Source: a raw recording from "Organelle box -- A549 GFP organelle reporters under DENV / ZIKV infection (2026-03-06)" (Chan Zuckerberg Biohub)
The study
Live A549 human lung adenocarcinoma cells, each well carrying one GFP-tagged organelle marker, were imaged in 3D every 6 h on a spinning-disk confocal in two uninfected wells, a Dengue-virus well and a Zika-virus well. This marker was filmed in 17 uninfected, 9 Dengue and 9 Zika fields.

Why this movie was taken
It is one uninfected control field, from well B3, in a collection made to follow organelles with and without infection; it was not chosen for what it shows. Left: GFP-tagged VPS35, a marker for retromer / endosomes, as a maximum projection that may not span the whole cell depth, reduced in size, gamma 0.7, with the brightest parts possibly saturated. Right: label-free phase of the same field, one plane. 0.353 µm per pixel. There are only 4 frames, at 0, 6, 12 and 18 h after the first; in the infected wells filming began a few hours after virus was added. Cells may move, divide or detach unseen between frames. Contrast is fixed; bleaching, drift and focus are uncorrected. Fields of one well may overlap and are not independent replicates.

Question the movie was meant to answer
In uninfected cells, what do the VPS35 signal, the cells and their coverage of the field look like over 18 h, as a baseline for infected wells?

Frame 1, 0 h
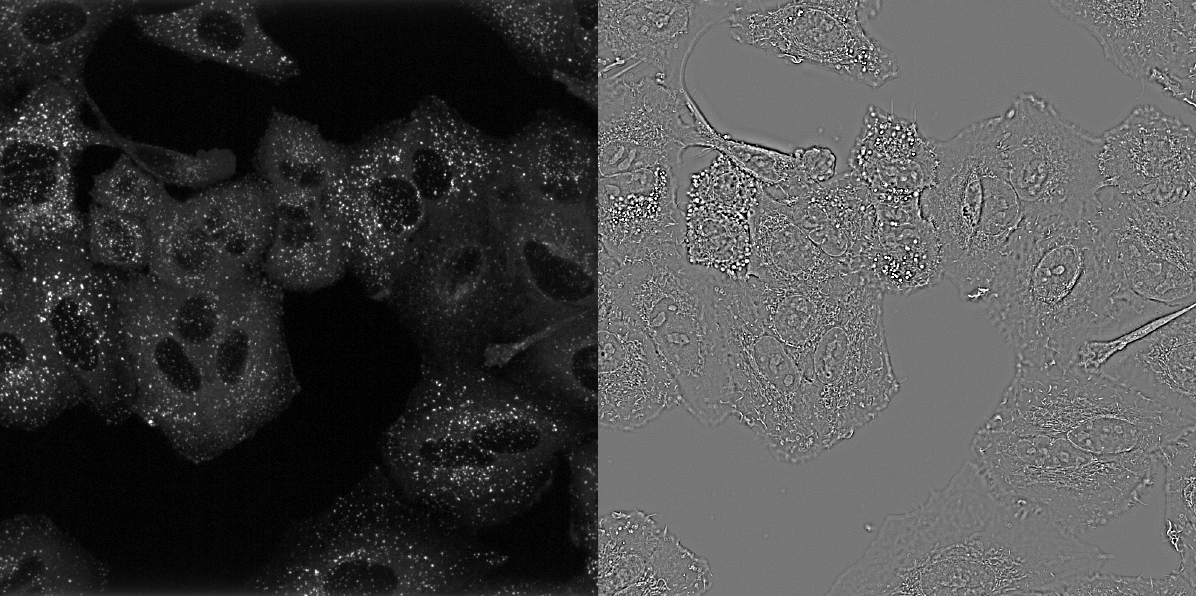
These A549 cells carry GFP on VPS35, the scaffold subunit of retromer. From other work, VPS35 joins VPS26 and VPS29 in the cytosol, and Rab7 and sorting nexins recruit the complex to endosomes, where it rescues receptors and transporters from lysosomal degradation and returns them to the Golgi or plasma membrane. Dengue and Zika virus enter through endosomes and remodel host membranes, so this uninfected field tests how much the retromer pattern, and the cells themselves, vary over 18 h without virus.

At the start, retromer is split between the two expected pools: discrete puncta, probably endosomes, scattered through the cytoplasm and often denser around the nucleus, and a dim diffuse cytosolic pool that leaves the nuclei dark. The few puncta over nuclei probably lie above or below them in the projection. Neighbours differ widely in punctum number and brightness, so heterogeneity precedes any infection, through expression level or endosomal activity.

The cells form spread, joined islands with broad free edges and open substrate, leaving room to migrate and proliferate. One narrow cell with a long tail and blunt end looks migratory, though a single frame cannot prove it. A few cells are packed with refractile granules, perhaps lipid droplets or vacuoles; none is clearly in mitosis.

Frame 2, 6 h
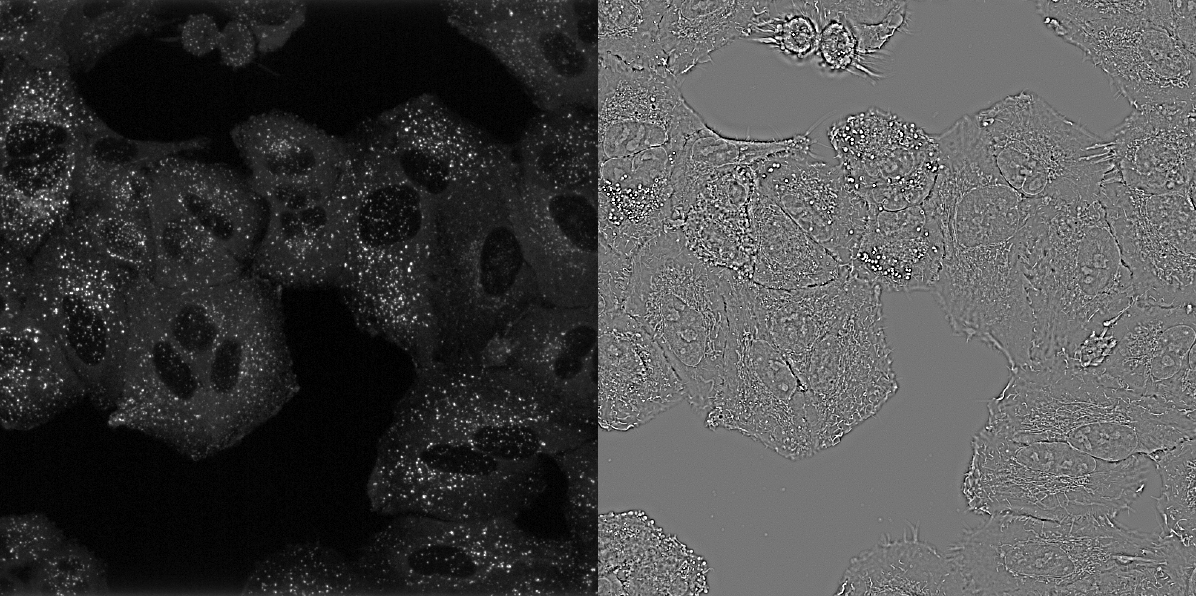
The uninfected cells are still growing and rearranging, and retromer keeps its two pools through it. Where a spread cell lay at the upper edge, two small, rounded cells now sit side by side, tethered by retraction fibres. They are most likely daughters just after division, although mitosis itself fell between frames; both still carry VPS35 puncta over a diffuse background.

The narrow, long-tailed cell no longer has its blunt end and probably flattened along the island's edge, which supports the earlier guess that it was motile. A second thin process, lying across the right-hand island at 0 h, has shrunk to a compact knob. Cells advance into the upper clearing and almost close a small opening at the lower right, presumably by actin-driven protrusion, so coverage rises from about 77 to 80%. The large lower clearing does not shrink, because a broad lamella beside it has been withdrawn as other edges advanced.

Puncta persist at similar density, about 42-45 per 1,000 µm² of cell. At one outer corner of the three-nucleus group a ruffled protrusion is bright in both diffuse and punctate VPS35. That region was already rich in puncta, so extra thickness may explain the brightness as well as endosome movement. At 6 h spacing, individual endosomes cannot be followed.

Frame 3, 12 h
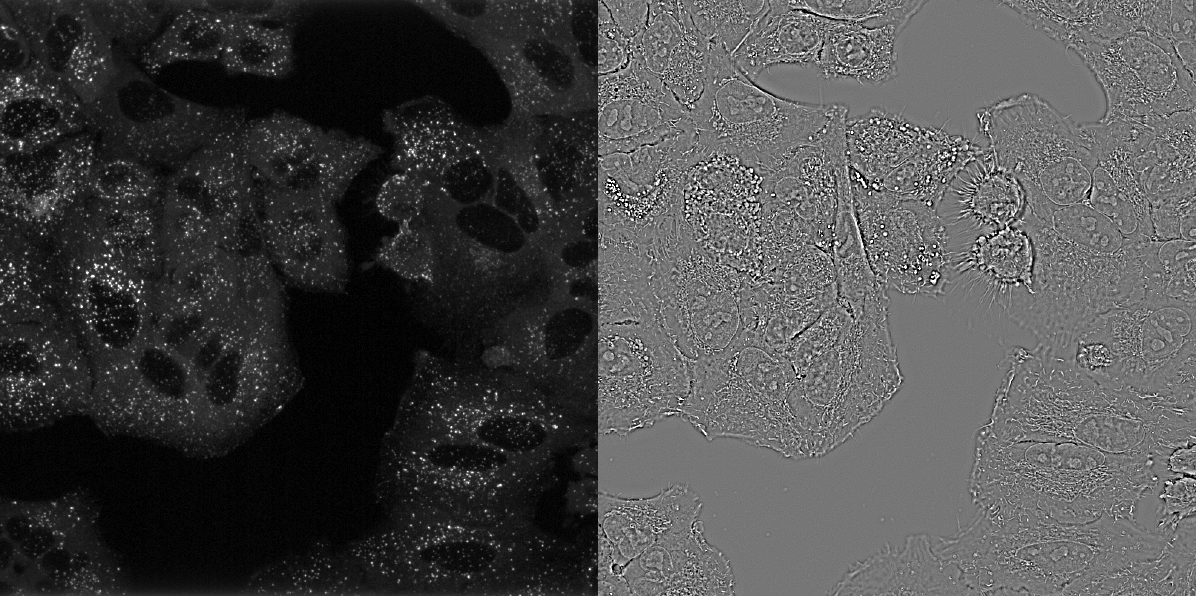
The uninfected cells are still cycling, and their endosomal retromer is passed on through division. The rounded pair at the upper edge has flattened into two adjoining spread cells, which supports reading them as daughters re-spreading after mitosis. At the near edge of the right-hand island, where a retromer-rich cell with a large nucleus sat at 6 h, there are now two rounded cells held by retraction fibres. They are most likely its daughters: a narrow, VPS35-bright neck still seems to join them, as a cytokinetic bridge would, and each keeps many puncta, so endosomes were probably shared out at division. A dimmer small, rounded pair at the right edge may be another division.

Rounding may also have opened the new gap beside the granule-filled cells, joining two clearings through a narrow channel. The loss is only local: cells advance enough elsewhere, mostly into the upper clearing, that total coverage still rises from about 80 to 84%. The formerly narrow cell has spread broadly along the upper edge, its thinness perhaps explaining its dim retromer signal.

Elsewhere the puncta-plus-cytosol pattern persists at unchanged density. The corner protrusion of the three-nucleus group has flattened and lost its brightness, yet puncta remain numerous behind it, so its glow at 6 h probably owed more to membrane ruffling and thickness than to endosomes gathering.

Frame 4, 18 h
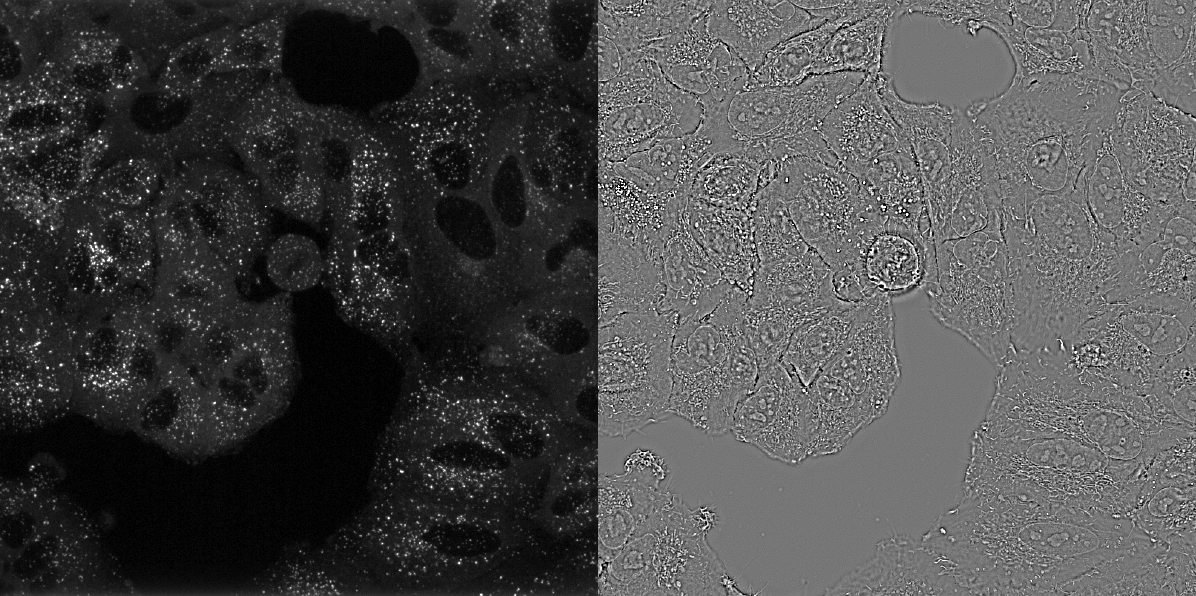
The uninfected cells are closing the sheet by re-spreading after division and advancing into open substrate, and coverage reaches about 89%. The rounded pair from 12 h has become two flattened, retromer-rich neighbours that bridge the islands, supporting their reading as daughters. The gap that joined the clearings is largely sealed, the upper clearing is now a small enclosed hole, and only the lower one remains large. The small pair at the right edge also seems to have flattened. In the left island, a retromer-rich cell with one large nucleus at 12 h has given way to two cells with smaller nuclei and equally bright puncta, probably another division.

Beside the remaining gap, a newly rounded cell about 20 µm across, perhaps one of the granule-filled cells, is very probably in metaphase. Its diffuse VPS35 is as bright as its neighbours' but drops to less than half in a central bar about 4 µm wide, and phase shows dense texture along the same bar, as expected of chromosomes aligned on a plate. Small, dim puncta are scattered around it, so retromer-bearing endosomes remain dispersed in mitosis.

The granular knobs on the lower-left island are most likely ruffling protrusions, since the cells beneath stay flat with intact nuclei and puncta; blebbing is less likely. As a baseline, then, retromer keeps its puncta-plus-cytosol pattern and its cell-to-cell differences, while positions, cell shapes and coverage change substantially without virus.

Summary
Retromer, reported by GFP-VPS35, is known from other work to be recruited from the cytosol onto endosomes by Rab7 and SNX3 (PMC6031384) and to rescue cargo from degradation. In these uninfected A549 cells it shows puncta, probably endosomes, over a diffuse pool at all four times, with strong differences between neighbours. At 0 h the cells form joined islands with wide clearings. By 6 h a rounded pair sits at the upper edge, the long-tailed cell has probably flattened, and a ruffled, retromer-bright protrusion marks one corner of the three-nucleus group. By 12 h that pair has spread, a second retromer-rich pair has rounded up at the right-hand island, and a gap has opened beside the granule-filled cells. By 18 h the second pair has probably spread, a large-nucleus cell in the left island has probably divided, the islands are bridged and the upper clearing is an enclosed hole. A newly rounded cell, very probably in metaphase, keeps a diffuse pool as bright as its neighbours' with small scattered puncta, both excluded from a central bar where chromosomes would lie. Continued proliferation and movement best explain these changes, though the earlier divisions themselves fell between frames.

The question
The movie answers this largely for one field. Uninfected cells keep punctate plus diffuse VPS35, mostly dark nuclei and marked heterogeneity. Detected puncta stay at 42-46 per 1,000 µm² of cell and mean cell signal changes by only a few per cent, so strong bleaching or focus loss is unlikely. Rounded pairs at 6 and 12 h and their flattened successors at 12 and 18 h show that rounding is normal here and should not be read as viral damage. Coverage rises at every step, from about 77 to 80, 84 and 89%, despite a local gap at 12 h; it also rises at every step in three other uninfected fields, where punctum density is about 34-49. One Zika-well field falls inside that density range, so density alone may not separate infected wells. No death is evident, but four frames cannot exclude it, and a few fields do not give well-level variation.

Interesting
1. In the left island, VPS35 puncta pack into bright clusters beside the nuclei of two neighbouring cells at 18 h, probably daughters of one retromer-rich cell that already had a cap of puncta on one side of its nucleus at 6 and 12 h. The polarised endosomes may sit near the centrosome and re-form around it after division, or the cells may be thicker there. I am fairly confident of the clusters, less of the lineage and cause. Minute-scale imaging with centrosome, Rab7 and Golgi markers, with and without nocodazole, would test it.

2. The outer edge of the three-nucleus group hardly moves over 18 h, mostly by a few micrometres, although nuclei behind it rearrange and appear more numerous by 18 h. Strong adhesion or low protrusive activity may anchor it while cells divide or exchange places. I am confident of the stable edge, less of the cause. Nuclear and membrane labels, paxillin imaging and 10-minute tracking would help.

3. The granule-filled cells are not alike. In a cell at the left border the granules stay massed beside the nucleus at all four times, and VPS35 there is about 1.5-2 times brighter than in the surrounding cells and cytoplasm. In the two pairs packed with granules, VPS35 shows no such match. The first may hold endosomal or lysosomal vacuoles and the others lipid droplets, although the thick region beside a nucleus could also look brighter. I am confident of the overlap and unsure of the cause. Lipid-droplet and lysosome dyes with GFP-VPS35 in single planes would discriminate.

